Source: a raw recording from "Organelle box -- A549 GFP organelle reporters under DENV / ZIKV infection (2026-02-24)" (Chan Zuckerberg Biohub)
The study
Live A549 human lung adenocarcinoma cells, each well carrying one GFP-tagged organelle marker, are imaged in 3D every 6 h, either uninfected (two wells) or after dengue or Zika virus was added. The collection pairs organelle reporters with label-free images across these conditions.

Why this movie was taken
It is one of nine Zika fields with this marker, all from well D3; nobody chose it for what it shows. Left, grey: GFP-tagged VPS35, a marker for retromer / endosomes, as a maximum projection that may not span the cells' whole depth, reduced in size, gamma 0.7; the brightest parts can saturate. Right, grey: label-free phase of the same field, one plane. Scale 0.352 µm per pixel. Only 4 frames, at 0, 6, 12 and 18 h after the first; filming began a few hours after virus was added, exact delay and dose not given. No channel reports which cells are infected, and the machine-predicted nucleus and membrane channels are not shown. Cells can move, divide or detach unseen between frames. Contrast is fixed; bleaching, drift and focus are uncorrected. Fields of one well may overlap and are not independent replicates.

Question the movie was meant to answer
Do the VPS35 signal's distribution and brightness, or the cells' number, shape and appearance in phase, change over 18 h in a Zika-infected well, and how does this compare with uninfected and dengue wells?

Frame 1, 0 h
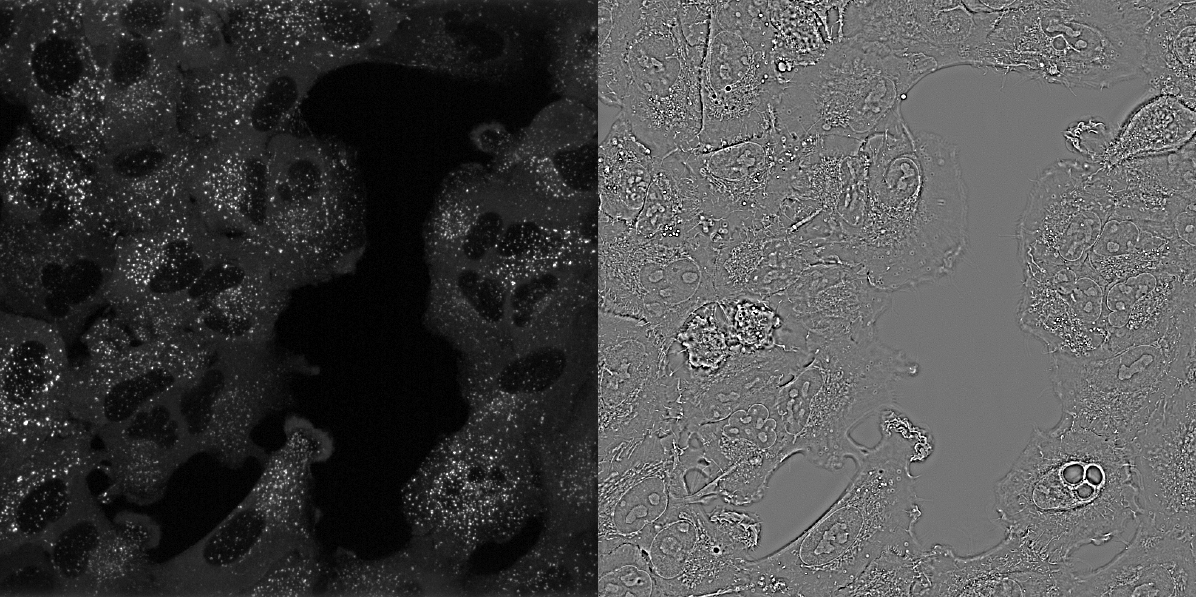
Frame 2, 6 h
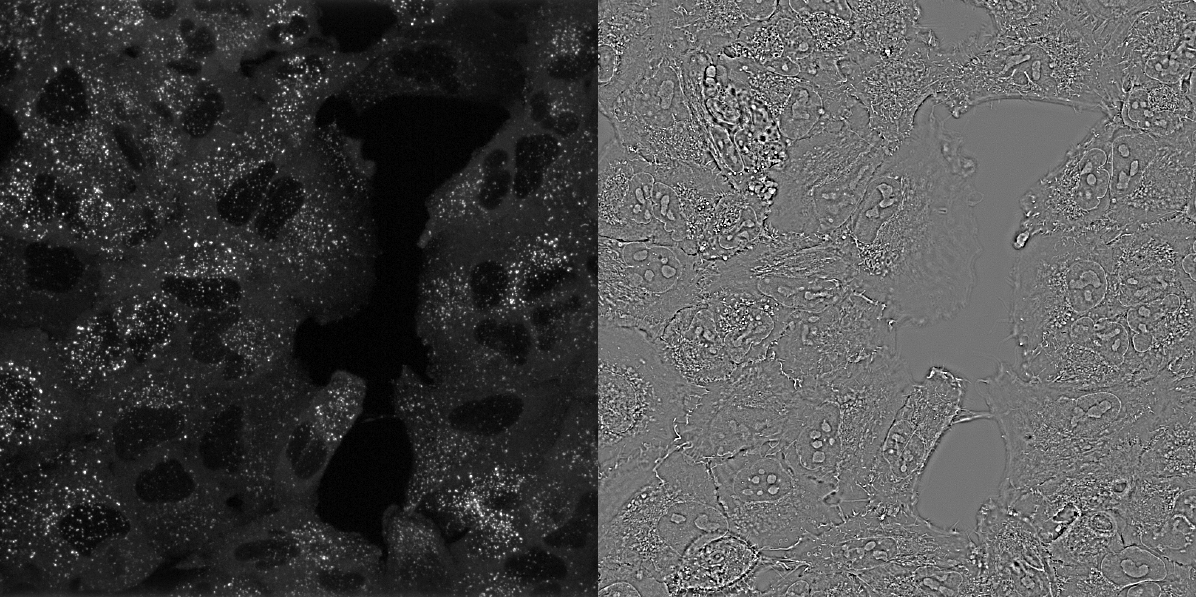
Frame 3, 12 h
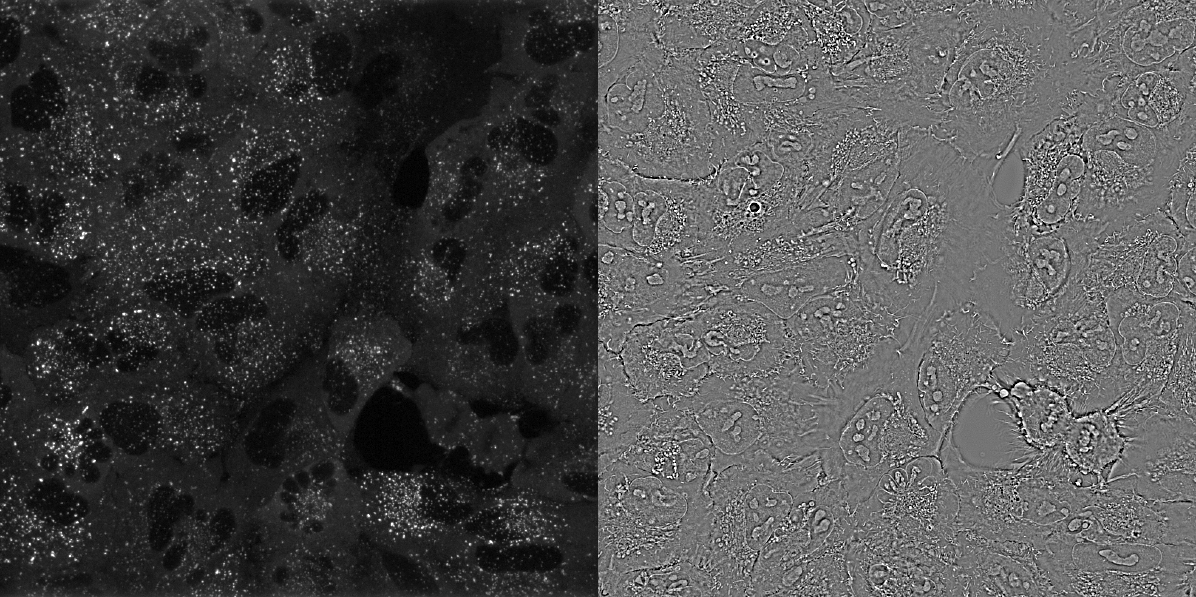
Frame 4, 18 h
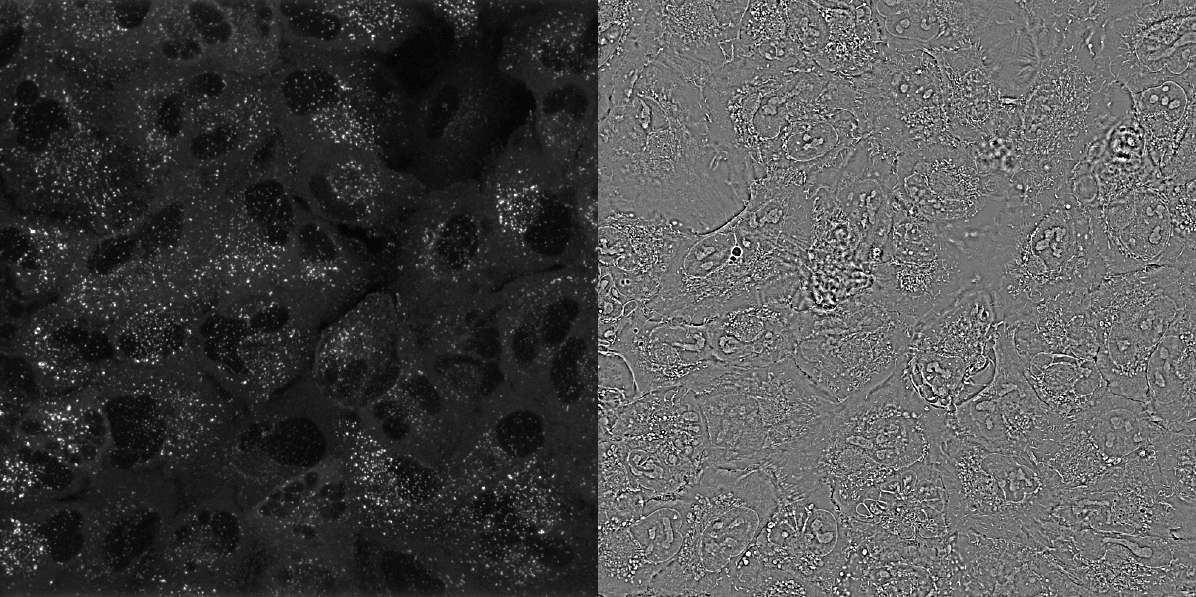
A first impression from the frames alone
One nucleus may go from notched to bilobed to a broken ring around a retromer-containing area. Seen: a notched or paired nuclear void occupies this place at 6 h. At 12 h a bent, bilobed void lies beside a faint VPS35 cluster, and at 18 h several dark lobes curve around a similarly faint retromer-containing area. Inference: if this is one cell, the nucleus deformed stepwise over about 12 h around a stable perinuclear hub. That would favour continuing force from microtubules, the centrosome or a growing viral compartment over a single faulty mitosis. The 6 h gaps leave time for an unseen division or replacement by a neighbour, and A549 nuclei can be lobed without virus.

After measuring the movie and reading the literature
Bent nucleus, then an untraceable broken ring
In one place in a Zika-treated well a bent nucleus is seen at 0, 6 and 12 h and several lobes in a broken ring at 18 h, but whether that ring is the same nucleus, its two daughters or a neighbour cannot be told from this movie, and bent or lobed nuclei are also found in uninfected wells.

What this finding needs most, the identity of the cell between 12 and 18 h, cannot be tested here. There is no membrane or nuclear channel, no z-stack, and the frames are 6 h apart.

The shapes themselves are in the pixels at this one site. A notched void of 174 µm2 at 6 h is followed at 12 h by a bent one of 227 µm2 with a faint VPS35 cluster in its concavity, and at 18 h by several lobes around a dim punctate disc. Their grey level is that of neighbouring nuclei. A bean-shaped nucleus with organelles on its concave side is already there at 0 h, so the early part of the story is mostly persistence of an existing shape.

The last step is ambiguous. At 18 h a straight phase line crosses the lobes, stronger and as straight as only 0.3% of 300 random paths, though I chose it because it stood out. Part of the dark arc lies on a phase-dark slit, and the nucleoli seen until 12 h are no longer visible. A post-mitotic-looking pair lay about 35 µm away at 12 h. These favour two abutting cells, sisters or neighbours, at about 60%. Other measurements do not. The strip of cytoplasm between the lobes is no brighter than strips inside multi-lobed nuclei elsewhere, cytoplasm level is equal on both sides of the line, and total void area is roughly conserved (227 to about 196 µm2). One nucleus breaking into lobes stays at about 30%. Because GFP is a maximum projection, overlap and clefts may account for part or most of the ring.

By eye, bent or lobed nuclei around VPS35 clusters occur in all five other movies opened, including two uninfected ones, where they are milder. In imperfectly blind scoring, multi-lobed voids were commoner in Zika fields in one draw (13/30 against 3/28), not in another (1/24 against 2/20), and pooled 14/54 against 5/48, p=0.07. Enrichment in the one Zika well is open. The stepwise sequence was traced in no other cell.

The record reports nothing on nuclear shape and no paper was found. The nearest paper I opened, PMC8699624, describes bean-like nuclei beside centrosome-associated Zika viroplasms in SNB19 cells. A live passage from bean to broken ring would be new, but is not established. Force, centrosome and virus as causes are all untested, and no channel shows this cell is infected. A membrane channel, the 3D stack and faster imaging would decide it.

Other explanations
Probabilities are for the 18 h pattern and sum to 1 with the best explanation, whose 60% divides about equally between (1) and (2).
(1) The 12 h cell divided into two lobed daughters (30%). For: similar halves, no visible nucleoli, 6 h is ample. Against: no mitosis seen.
(2) A neighbour moved in (30%). For: rearranging, closing gap with a contracted pair nearby. Against: nuclei near (425,393) and (520,432) are closer candidates for that pair.
(3) One nucleus lobulated stepwise (30%). For: conserved area, equal cytoplasm level, concavity facing the cluster at 0, 6 and 12 h, lobe-ring cells elsewhere with similar strips. Against: the phase line and slit; already bent at 0 h. A viral replication compartment is one possible cause within this (at most 10%): bean-shaped nuclei beside Zika viroplasms are published, but no channel marks infection, and uninfected cells also bend. Microtubule or centrosome force is equally untested.
(4) Vacuoles, clefts or projection overlap making most of the pattern (10%). Likely for part of the arc.

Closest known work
Nearest, passages read: PMC8699624. In Zika-infected SNB19 cells the ER forms a toroidal viroplasm beside the nucleus, around the centrosome, and the nucleus is typically distorted into a concave "bean-like" shape; DENV-2 forms similar compartments. Same: concave nucleus around a juxtanuclear area. Differs: another cell line, fixed and stained with ER and viral markers. Left as new would be a live step from bean to broken ring, which this movie does not establish.
PMC13288479 (passages read): Zika and West Nile replication vesicles cluster on one side of the nucleus at the MTOC in A549 cells; nuclear shape not described in the passages read.
PMC10754076 (passages read): live Zika ER compartments converge near the nucleus, insensitive to nocodazole; no lobing in the passages read.
PMC13517270 (passages read): NS3 alone makes a replication-compartment-like structure at the nuclear periphery.
PMC4350100 (abstract only): nuclear lobulation after faulty post-mitotic reassembly; no virus.
PMC516025 (abstract only): cytoskeletal perturbation and lobed nuclei in HL-60 cells.

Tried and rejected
The GFP strip between 18 h lobes as proof of two cells: dropped, because strips between lobes of by-eye multi-lobed nuclei are as bright (22-43 against 26-32). Cytoplasm level across the line: no difference, which goes against two cells with different expression.
Automatic solidity in six movies: medians 0.81-0.92, conditions overlap, Zika slightly lower. Rejected because the extreme objects were clefts and dim cytoplasm.
Hidden-label scoring: draws disagree. I had already seen the fields and recognised some patches, including this case; fragments of one nucleus could be drawn twice in draw 1; draw 2 excluded neighbours of earlier picks, which may deplete fragmented nuclei. One Zika well, two uninfected wells, unequal density, so p values treat non-independent voids as independent.
Other candidate cells near (300,220) and (350,370) fit the description less well. Phase registration failed.
Projection and processing: GFP is a maximum projection that may miss depth, so stacked nuclei, clefts or a nucleus under the cluster could produce lobes or a ring; phase is one plane only. Gamma and reduced size affect absolute grey levels and areas but would not create the lobes. Fixed contrast, no averaging; only 4 time points excerpt the process.

